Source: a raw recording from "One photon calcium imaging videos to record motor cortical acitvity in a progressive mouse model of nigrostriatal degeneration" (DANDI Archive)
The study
The authors image the primary motor cortex (M1) repeatedly, at several ages, in freely moving MitoPark mice, which gradually lose nigrostriatal dopamine neurons, and in controls, during a reach-to-grasp task. They ask how cortical activity and skilled movement relate to declining striatal dopamine.

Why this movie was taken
It is one of many recordings, not chosen for what it shows. Control mouse ncb1898, 14-week age point; cells listed as layer 5 intratelencephalic (IT) neurons. Virally delivered CaMKII-GCaMP6f brightens as calcium rises when a neuron fires. One-photon head-mounted microscope, side view through a prism lens, 20 Hz. Left: fluorescence with out-of-focus glow, fixed contrast; any blood vessels look dark. Right: same field, local dF/F (-0.5% black to +6.3% white) after subtracting a 25 px blur, which removes field-wide changes, and zeroing each pixel at its 25th percentile; active neurons flash as bright spots, and vessel edges can show with motion or width changes. The clip is an excerpt, 0 to 59.45 s, 171 frames of 7 averaged raw frames (about 0.35 s each), so faster events are blurred. No motion or bleaching correction. Scale and reach times are not given; orientation may be rotated or mirrored.

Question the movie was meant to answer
Which neurons in the M1 field change calcium, when and where, in a control mouse during a reach-to-grasp session?

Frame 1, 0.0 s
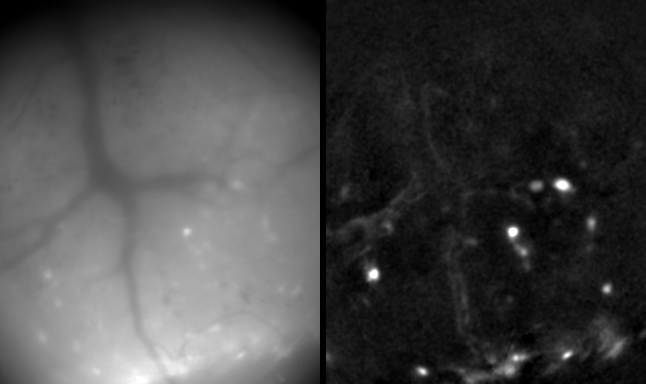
A sparse subset of layer 5 neurons already has raised calcium as the excerpt opens, while most of this M1 field is quiet. The cells, listed as intratelencephalic pyramidal neurons, link cortical areas across both hemispheres and project to striatum; other work ties such neurons to preparing and shaping skilled forelimb movement. When one fires, voltage-gated channels admit calcium, which GCaMP6f binds and reports. Its signal outlasts the spikes by hundreds of milliseconds, so a bright soma probably marks a recent burst rather than single spikes.

Several compact, soma-sized spots stand well above their own low baseline: a pair near the end of the vessel's side branch, one in the tissue below that branch, one across the descending vessel, and others toward the brighter edge of the field. The weaker string trailing from the central cell could be a process of that neuron or dimmer neighbours; shared timing would help decide. The branching vessel appears dark because blood absorbs light, and its faint dF/F outlines probably reflect slight motion or diameter change, not firing.

With dopamine innervation expected to be intact in this control, the recording asks which neurons are recruited, and when. Reach times are absent, so this activity cannot yet be tied to movement.

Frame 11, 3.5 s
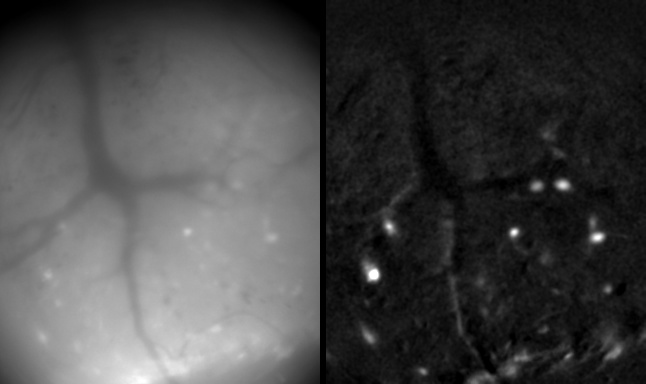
The active set of layer 5 neurons turns over within a few seconds. A small cell below the central neuron and a larger one beside it brighten by 0.7 s, and the small one fades by 2.8 s. Several cells across the descending vessel then rise, one of them beside the lower side branch, and with a cell far on the opposite side they reach their peaks at about 2.4-3 s. Such nearly shared timing suggests common input, perhaps thalamic or cortical, but 0.35 s averaging cannot establish order or connections.

The pair near the vessel tip is driven again by 1.8 s and then declines, whereas the central neuron only falls from the first frame. In mouse visual cortex virally expressed GCaMP6f took about 0.35 s to halve, varying widely between cells [PMC4177405]. Here calcium falls smoothly over seconds without a new rise, so the lasting brightness is not good evidence of continued firing; clearance may simply be slow. The trailing string's main bead fades sooner than the central soma, fitting a small neighbouring neuron crossed by, or joined to, a thin process.

By 3.5 s the tissue has shifted slightly, but two faint sources above the pair hold their place relative to the vessels, so dim neurons there are plausible.

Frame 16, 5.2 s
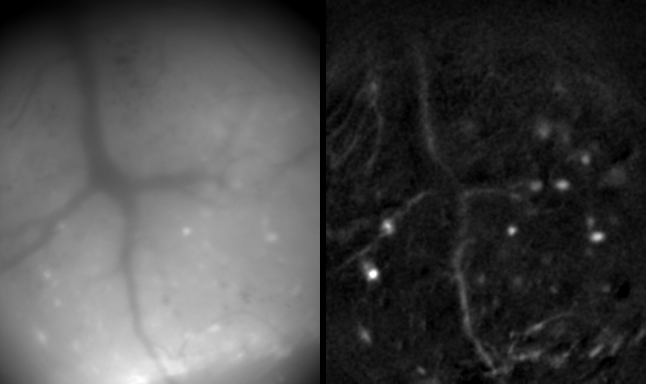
Calcium drains from the early layer 5 core while other cells join weakly above the side branch. The two strong cells across the descending vessel, the cell near the opposite edge and both members of the pair passed their peaks by about 3 s and now decline smoothly, as does the central neuron. None rises again, so what remains bright is probably left-over calcium being cleared rather than continued firing.

Above the pair, a faint patch farthest from the branch peaks around 4.2 s and fades; the nearer one, already faint at 3.5 s, strengthens by 4.9 s, and another cell toward the field edge by 5.2 s. A small cell across the descending vessel also flashes near 4.2 s. The blurred outlines of the upper sources suggest somata outside the focal plane, and their staggered timing need not mean activity spreads between them.

At 5.2 s vessel edges throughout the field brighten within one frame as the central soma shifts slightly, which fits brain movement better than vessel narrowing or firing. Whether a reach caused it is unknown.

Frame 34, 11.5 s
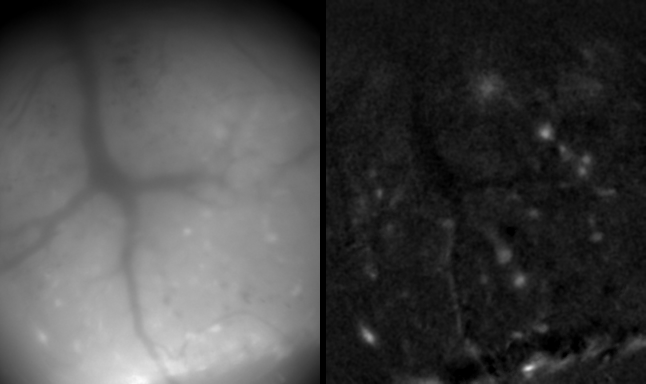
The early core of layer 5 neurons falls quiet while a different set takes over. The two strong cells across the descending vessel, the central neuron and the pair lose calcium along smooth, nearly exponential curves with time constants of about 4-6 s and no new rise. This could be slow clearance after firing has stopped; tapering firing cannot be excluded.

Below the central neuron, a blurred soma with a tapering process lights up by about 6 s, weakens slightly and strengthens again by 11.5 s. Soma and process brighten together, so this is probably one neuron and its dendrite. It lies apart from the earlier trailing string, and its process points the other way. Its lower neighbour climbs in steps through the whole interval, a cell far across the descending vessel fires again from about 7.5 s, and an elongated cell beyond the branch tip appears by 9-10 s, so several neurons are newly driven.

By 11.5 s, several cells above the side branch and a diffuse, probably deeper source rise within about a second, suggesting shared input. Vessel edges come and go repeatedly, fitting brain movement. The central cell's dark spot probably marks its return to rest, because its own zero level includes long active stretches; it need not mean inhibition.

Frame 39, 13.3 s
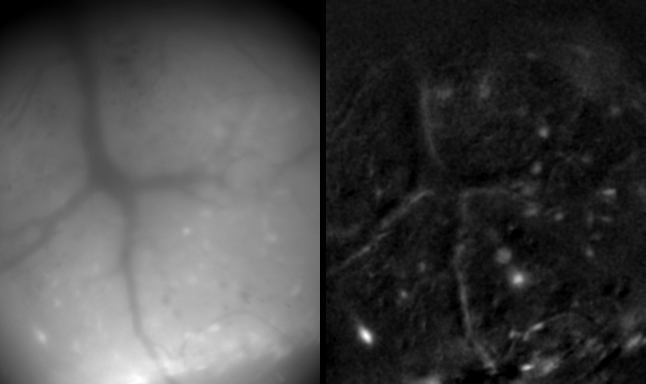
The layer 5 group above the side branch fades from 11.9 s, its cells declining at different rates, while a neuron far across the descending vessel strengthens to a peak at about 12.6 s. A thin process then appears, tapering from that soma, probably a dendrite filling with calcium from back-propagating spikes, though brighter emission may only make it detectable. It runs roughly parallel to the process of the soma below the central neuron and points the same way, as expected if both are apical dendrites pointing toward the pia in this side view.

The latter process dims by 13.3 s while its soma stays near its peak. Smaller compartments often clear calcium faster, and the dimming remains when the tissue shift is allowed for. The lower neighbour rises again to 13.3 s, so it is still firing.

The diffuse source also fades as a fainter patch rises beside the upper vessel, perhaps another deep neuron. From 12.9 s vessel edges brighten together, again suggesting movement, but two of the new spots hold their place relative to the vessels: the cell just above the branch and the elongated one beyond the branch tip. Both are probably firing; the fainter spots around them are not secure.

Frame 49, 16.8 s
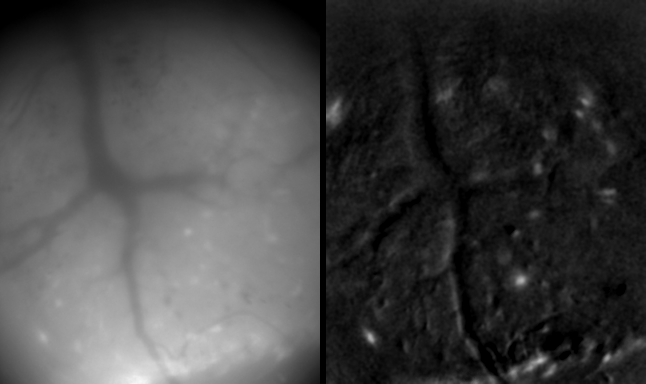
Layer 5 activity shifts again, first to cells around the side branch and then to a scattered group farther above it. By 14.0 s the vessel outlines have faded, yet the elongated cell beyond the branch tip, active earlier, brightens with a second band beside it and stays high through 15.0 s. That supports real firing there, whereas several other spots vanished with the outlines and were probably movement. The two bands share their time course, so they could be two cells or parts of one.

The central neuron briefly reactivates to a peak at 14.0 s, so it was not lastingly silenced. The cell just above the branch climbs to a peak near 15.0 s as its upper neighbour weakens. By 15.7-16.4 s, compact cells near the far upper edge brighten with diffuse sources near the top and across the upper vessel, perhaps through shared input to neurons at different depths.

The bright cell below the central neuron gains calcium once more, to about 15.0 s, and only then declines, while the one far across the descending vessel has been falling since 12.6 s. At 16.8 s paired dark and bright vessel flanks indicate tissue displacement; the cell above the branch had begun to dim before it, so that decline is probably real.

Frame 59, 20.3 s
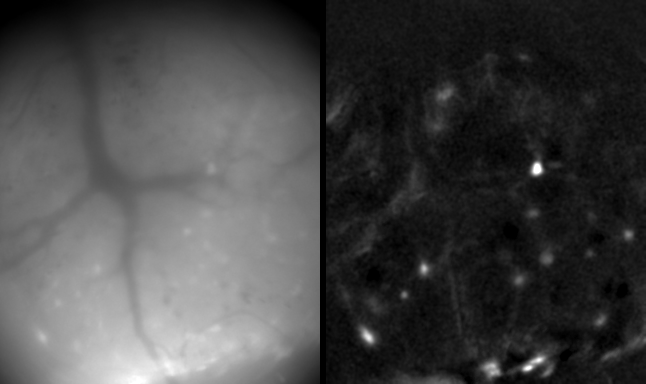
One layer 5 neuron just above the side branch now fires far more strongly than its neighbours. Its calcium climbs from 17.1 to 19.6 s, about 2.5 s of continuing entry that implies repeated firing, then dips slightly by 20.3 s although the dF/F display still shows it at the ceiling. Faint strands fan from it away from the branch around 19.2 s and weaken by 20.3 s while the soma stays bright. They are probably its dendrites, loaded by back-propagating spikes and clearing faster.

The far upper group fades as other cells join in staggered order. Across the descending vessel, a small cell rises by 17.8 s and another from 18.2 s to 20.3 s, while the strong cell there, which had been falling, fires again between 18.2 and 19.6 s. A cell near the field edge and one on the field-edge side of the central neuron also climb. This fits changing input to individual cells better than one shared volley.

The central neuron stays dark even as the vessel flanks fade, so low calcium relative to its own baseline is likelier than movement; that need not mean inhibition.

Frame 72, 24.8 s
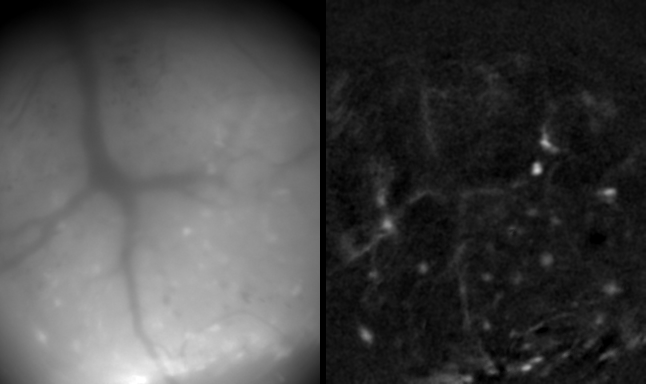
Layer 5 activity passes to new neurons after the dominant cell above the side branch fires a last time. That cell stays at the display ceiling through 22.4 s, but its calcium peaks at 21.0 s after a second short rise and then falls steadily, so its firing probably stopped or dropped sharply near 21 s. Its strands strengthen with that rise, and a separate spot beside the soma flashes at the same moment. The curved source just beyond it steps up at 22.8 s and again at 24.8 s while that soma falls. This opposite timing favours a second neuron with its own process over the first cell's dendrite.

Blurred sources high above the branch peak around 21.0 s and fade, and so does the neuron on the field-edge side of the central cell. A neuron beyond the branch tip joins by 23.4 s. The strong cell far across the descending vessel declines at the same slow rate as after its earlier peaks, a time constant of roughly 7-8 s, which points to that cell's own calcium clearance rather than tapering firing.

At 24.8 s the neuron beside the lower side branch, active earlier, brightens again with a diffuse source above it; both climb steadily from about 23 s with little tissue shift, so firing is likely. The central neuron's dark spot is gone as its calcium starts to rise from rest.

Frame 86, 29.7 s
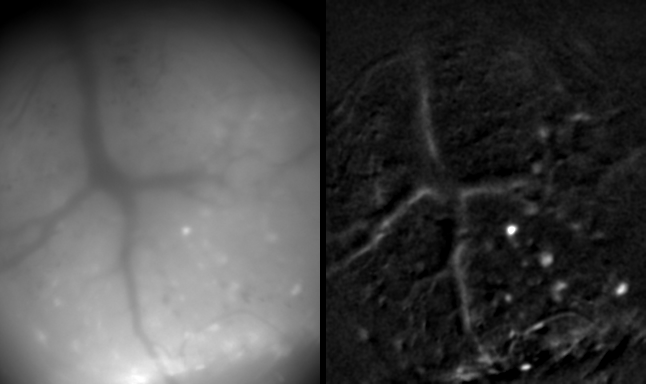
The central neuron, silent for most of the past 15 s, becomes the field's most active layer 5 cell. Its calcium rises weakly to 25.5 s, pauses, then climbs from 26.2 to 28.7 s, about 2.5 s of continuing entry that implies repeated firing, before it starts to fall by 29.7 s. A thin process grows brighter with the soma from 27.3 s, while the neuron on its field-edge side is still dim. The process runs unbroken from the soma along the path of the earlier trailing string, so it is probably this cell's dendrite; the string's bright bead is absent now, as expected if the bead is a separate neuron lying on that path.

The neighbouring neuron brightens by 28.0 s. Two adjacent cells nearer the field edge rise earlier, by 26.6 s; the inner one declines and the outer surges again from 28.3 s. More compact cells join at 29.0 s, when vessel outlines have almost vanished, making genuine firing likely. These staggered onsets suggest changing inputs to individual neurons rather than one common volley.

Meanwhile the cells above the side branch and across the descending vessel fade. Vessel edges return at 29.7 s, but the process is shorter even allowing for the shift, so calcium in it is probably declining.

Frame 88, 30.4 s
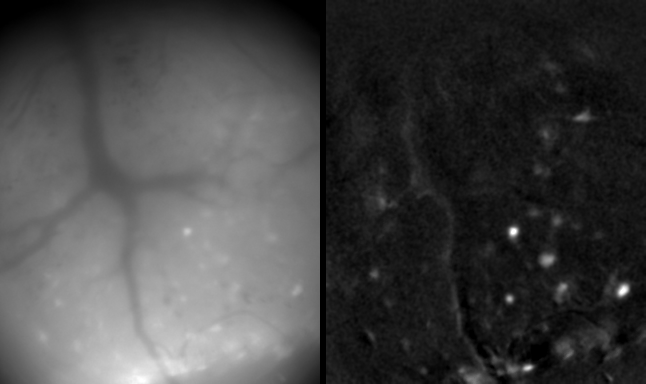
Several layer 5 cells are still being driven as the central neuron begins to recover. As the vessel outlines fade over 0.7 s, the central neuron and the one on its field-edge side stay bright but are already falling from peaks near 28.5 s, so their brightness probably reflects calcium not yet cleared. The outer cell near the field edge rises to 30.4 s and is probably still firing. The small cell nearer the lower vessel brightens again by 30.4 s, as does an elongated source in the far upper group. The early strong cell across the descending vessel reappears as a small spot at 30.1-30.4 s, in the place where it was active before, so its rise is probably real.

The central cell's process stays short as the outlines weaken, making real calcium decline in the dendrite likelier than movement alone, although the tissue still shifts: the descending vessel's faint outline moves to its other flank. The bright arc near the lower vessel vanishes with this shift, so it was probably displacement. The faint spot above the lower neuron also flashed near 25.2 s, when that neuron was dim, so it is probably another cell rather than its dendrite.

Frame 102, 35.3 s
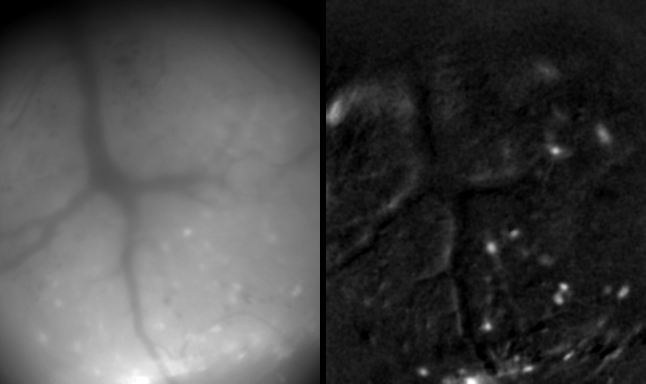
The layer 5 cells that led at 30 s lose calcium while other neurons take over. The central neuron falls from 28.7 s through 35.3 s with a time constant near 6-7 s, close to that of its first decline, so slow clearance probably sets the pace and firing need not have continued; its neighbour falls likewise. Near the field edge, a blurred source resolves by 32.2 s into two compact spots that rise together in steps at about 31.8 and 33.9 s, with a thin process leaving them, then fade. Such matched steps fit two strongly coupled cells or two parts of one neuron. The inner edge cell also peaks near 33.9 s.

A neuron between the central cell and the descending vessel is faint at 34.6 s and bright at 35.3 s, with a process trailing from it, probably a dendrite loaded by back-propagating spikes. Another cell brightens lower beside that vessel, and compact and elongated sources appear above the branch tip. Their closely timed rises could reflect shared input.

The small cell across the vessel peaks near 30.8 s and fades. From 32.9 s the vessel flanks reverse contrast and hold, probably a tissue shift of about half a pixel. The patch beyond the upper vessel still rises in two steps while the shift is steady, so a deep neuron is likely there; the arc beside it is not secure.

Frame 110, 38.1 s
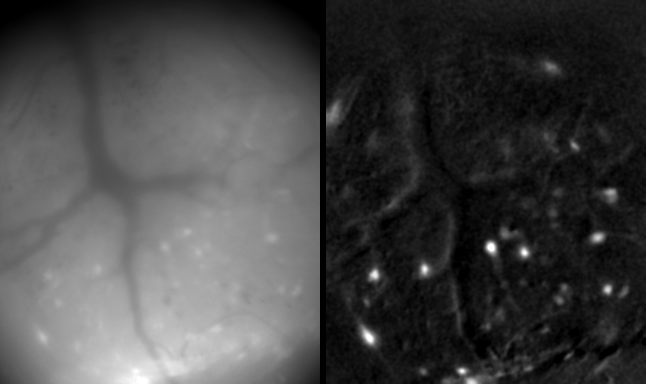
Layer 5 recruitment spreads across the field over about 2 s as the earlier group wanes. The neuron between the central cell and the descending vessel gains calcium from about 34.3 to 37.4 s, some 3 s of continuing entry that implies sustained firing, and then begins to fall. Its long process brightens with the soma by 36.4 s, then weakens by 37.8-38.1 s, supporting a dendrite that clears calcium sooner than the soma. It points away from the direction taken by the dendrites seen at 12-13 s, so these processes cannot all be apical.

A neuron just below the central cell rises from 35.0 s to 38.1 s. Across the descending vessel, the cell closest to it and the far strong one are clear by 36.4 s, and a third joins at 37.1 s. Three more near the opposite edge are raised by 37.8 s. Steady vessel flanks argue against movement as the cause. The spread and staggering suggest a broad change in input, met at different times by individual cells, rather than one volley.

The first cells above the branch tip, the one beside the lower vessel and the pair near the edge fade, though two others above the branch flash at 37.8 s. The central soma is near rest; the bright rim beside it rises and peaks at 37.8 s on its own, so it is probably a dim neighbouring cell.

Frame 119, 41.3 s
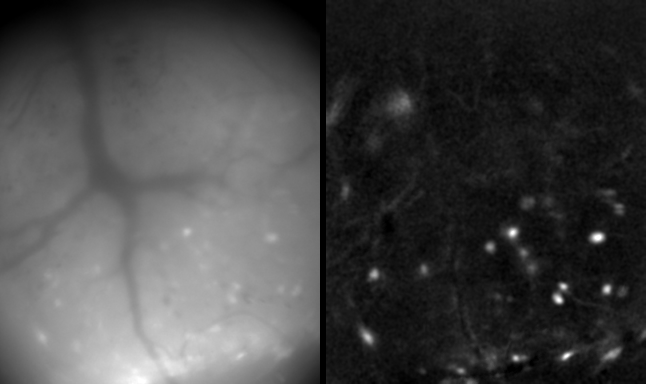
The central layer 5 neuron fires again as much of the 38 s group winds down. Its soma stays near rest, with the neighbouring rim source beside it, through 39.9 s, then brightens by 40.6 s and strongly by 41.3 s, so the silence again ended quickly. The cell just below it was already fading, which marks it as a separate neuron; a blurred source farther along appears with the central soma and could be its dendrite or another cell.

Durations differ among neighbours. A small cell low in the field peaks near 39.2 s and is almost gone by 41.3 s, fitting a brief burst. The adjacent pair below rises together by 40.2 s and again after 41 s. Two cells nearer the edge gain calcium to peaks at 39.6-39.9 s; both stay bright, but they are falling by 41.3 s, so the brightness alone does not imply continued firing. Thin processes beside the pair and one edge cell are probably dendrites. Sources just below the side branch and beyond its tip flash at about 40.6-40.9 s.

The strong vessel flanks fade by 38.5 s as the tissue moves back, while the cells stayed bright. A diffuse source beside the upper vessel strengthens as outlines fade at 41.3 s, making a deep neuron likelier.

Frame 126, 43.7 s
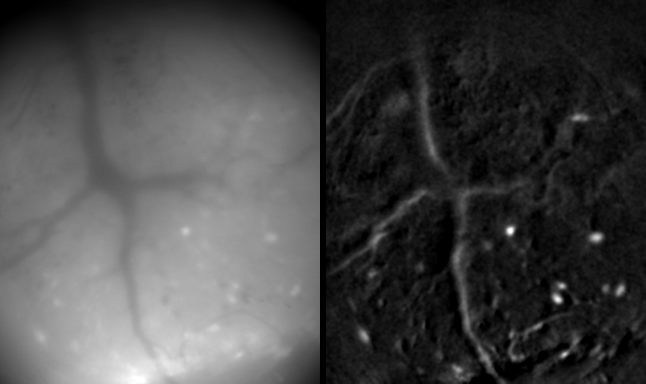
The central layer 5 neuron keeps its calcium high while most of the cells around it fall quiet. Its calcium peaks at 42.0 s and then declines at its usual slow rate, so it has probably stopped or slowed firing although the soma still looks bright. The beaded string beneath it looks continuous with the soma at 42.0 s and then fades by 43.0 s, which fits a dendrite clearing calcium first, although the separate cell just below could supply part of it.

The neighbour toward the descending vessel, the cells across that vessel and the faint ones near the branch tip decline, several of them already dimmer by 42.7 s, before the vessel outlines strengthen. The adjacent pair rises together to about 42.5 s, with a thin process visible through 43.0 s. Near the field edge, the outer cell rises to 42.0 s and then holds while its neighbour falls, so it is the brighter by 43.7 s; this suggests independent drive.

An elongated source high beyond the branch appears at 42.7 s and strengthens. It has the shape and place of the source active near 30 s, so it is probably the same neuron recruited again. From 43.0 s all vessels light up with dark flanks as somata shift slightly, so tissue movement makes the late dimming and the looping streaks near the lower edge insecure.

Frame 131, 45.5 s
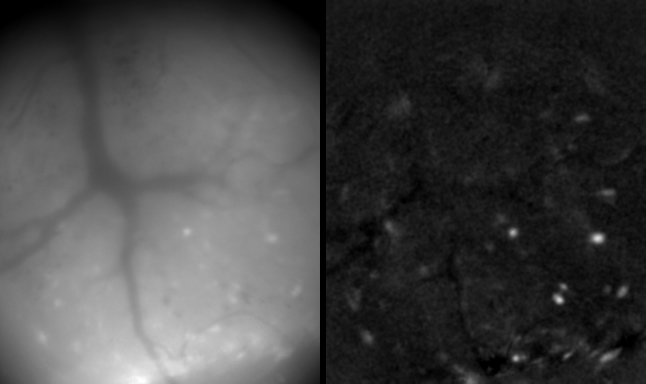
Most active layer 5 cells are now losing calcium, each at its own pace, while a few new ones rise. The central soma dims steadily from 44.4 to 45.5 s, continuing its decline from 42.0 s. The brightest cell toward the field edge and the stronger member of the adjacent pair look steadier, but both clear calcium slowly after every peak, so this need not mean continued firing; the first does gain a little at 45.5 s, fitting a brief new burst. A faint source beside the central soma, toward the branch, emerges from 44.8 s as that soma declines and peaks near 45.1 s even allowing for displacement, which fits another neuron better than its dendrite.

The vessel outlines peak near 44.1 s and almost vanish by 45.5 s, as expected if the tissue moves back. Most of the looping streaks at the lower edge fade with them and so were probably displacement, but compact spots remaining there could be active cells. The diffuse source beside the upper vessel also survives, supporting a deep neuron.

Beyond the branch, the elongated source weakens, while the wedge-shaped neuron near the branch tip, active several times before, starts to rise at 45.1 s with a short stretch of process.

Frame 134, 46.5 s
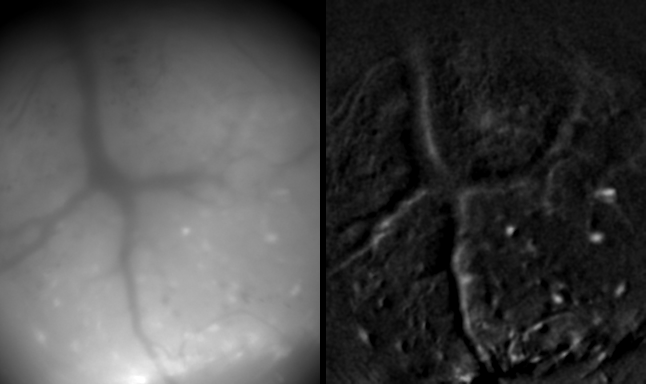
The neuron with the short process beyond the branch tip becomes one of the field's strongest layer 5 sources, while several others lose calcium. Its wedge brightens by 46.2 s and peaks at 46.5 s, where it also shows in the raw fluorescence, so it is probably firing in a burst. A cell on the edge of the lower descending vessel also rises from 45.8 s, but displacement makes it hard to separate from the vessel flank in these frames.

The elongated source higher up is weak by 45.8 s and nearly gone by 46.5 s, when the shift also reduces it. The bright cell toward the field edge dims from 46.2 s after its small gain, and the adjacent pair declines. These changes began before the strongest displacement and follow the slow falls already under way, so they probably show calcium being cleared. The faint source beside the central soma weakens within about 0.7 s, fitting a brief, weak response.

From 45.8 s, the vessels gain one bright and one dark flank as the somata shift slightly together, which favours brain displacement over vessel dilation. The lower loops return with it, supporting displacement there too. The diffuse patch rising above the branch could be a deep neuron, but is not secure.

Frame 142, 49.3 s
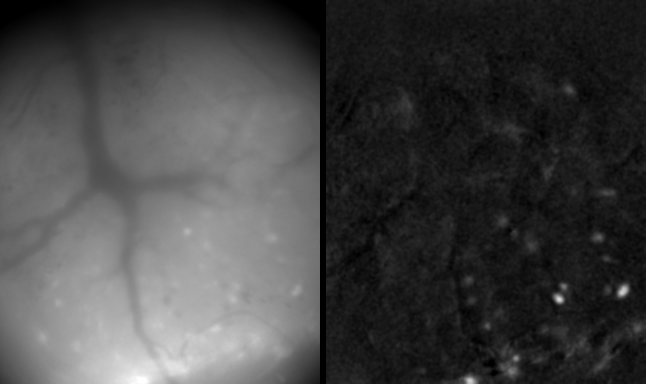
The outer layer 5 neuron at the field edge fires strongly again while the central neuron and the wedge beyond the branch tip lose calcium. The edge cell jumps from dim at 46.9 s to the display ceiling by 47.6 s, peaks at about 47.9 s and stays bright as the vessel outlines fade. The jump marks a burst; the slow fall after it probably reflects this cell's slow clearance. The adjacent pair rises later, to 49.0 s, its two spots again together, separately from the outer edge cell. Shared drive would explain this, but so would two parts of one neuron.

A small elongated source between the wedge and the edge cell, seen once before near 8 s, appears around 47.6 s with a thin process, then weakens by 49.0 s, fitting a brief burst. Two compact spots beside the lower vessel remain at 46.9 s when the vessel outlines weaken, peak at about 47-48 s and outlast them, so they are probably neurons that fired in this interval.

At 49.0 s a far upper cell lights up with diffuse, probably deeper sources, then dims. The earlier patch above the branch persisted at 46.9 s as the outlines weakened, making a deep neuron likelier. The lower loops largely fade with the displacement.

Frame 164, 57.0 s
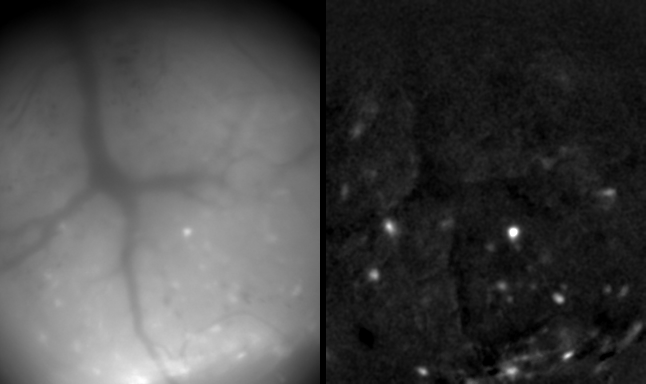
Layer 5 activity returns to the central neuron and spreads across the descending vessel as the edge group winds down. The cell beside the central soma, toward the branch, climbs to 51.4 s while the central soma is dark, then fades as the latter rises from 52.5 s. This opposite timing strengthens the case for a separate neuron. The central cell gains calcium for about 3.5 s, to 56.0 s, which implies sustained firing, and is falling by 57.0 s; a thin process beside it at 54.6 s is probably its dendrite.

The neuron nearer the descending vessel is bright by 53.2 s, and two cells lower down by 54.6 s; all weaken by 57.0 s. Across that vessel, one cell brightens by 54.6 s and another later, both peaking near 56 s and outlasting large outline changes, so real firing is likely. The elongated source higher there peaks earlier and fades.

The inner edge cell and the adjacent pair reach their peaks together at about 52.5 s, suggesting that they shared input this time. They then fade at different rates: the inner edge cell and the smaller pair spot quickly, the stronger pair spot slowly, as after earlier peaks, so unequal clearance explains the difference without separate drive. The outer edge cell has mostly been declining since its burst near 48 s. A compact spot near the lower edge peaks near 50.8 s and survives as the loops weaken, probably an active cell.

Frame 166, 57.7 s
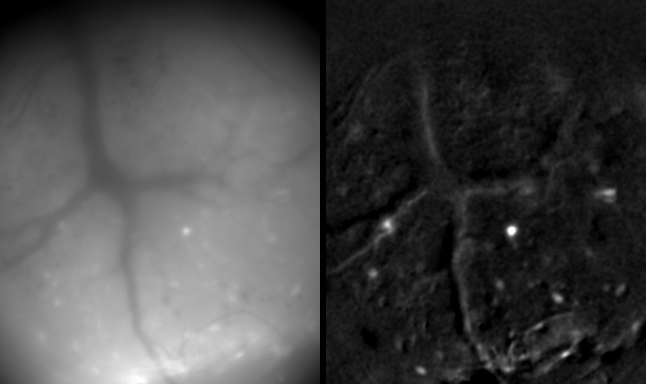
The central layer 5 neuron still holds raised calcium through another tissue shift, but the level has been falling since 56.0 s, so the brightness more probably reflects slow clearance than continued firing. It also remains distinct in the raw fluorescence, which vessel-edge artefacts would not explain. The two cells across the descending vessel, the stronger member of the adjacent pair and the neuron nearer that vessel all dim, continuing declines that began earlier, with displacement adding to the apparent loss.

By 57.4 s, vessels throughout the field gain a bright flank with a dark one beside it, while the somata move slightly together. That again favours brain movement over dilation. The elongated source beside the upper vessel drops within the same frame, but allowing for the shift it only continues its slow fall, so its loss is displacement.

The wedge beyond the branch tip keeps gaining calcium, as it has since about 56 s, and is probably firing. By 57.7 s it looks broader and striped; it had the same two bands at 14-15 s, when the tissue was steadier, so movement is a weak explanation for them.

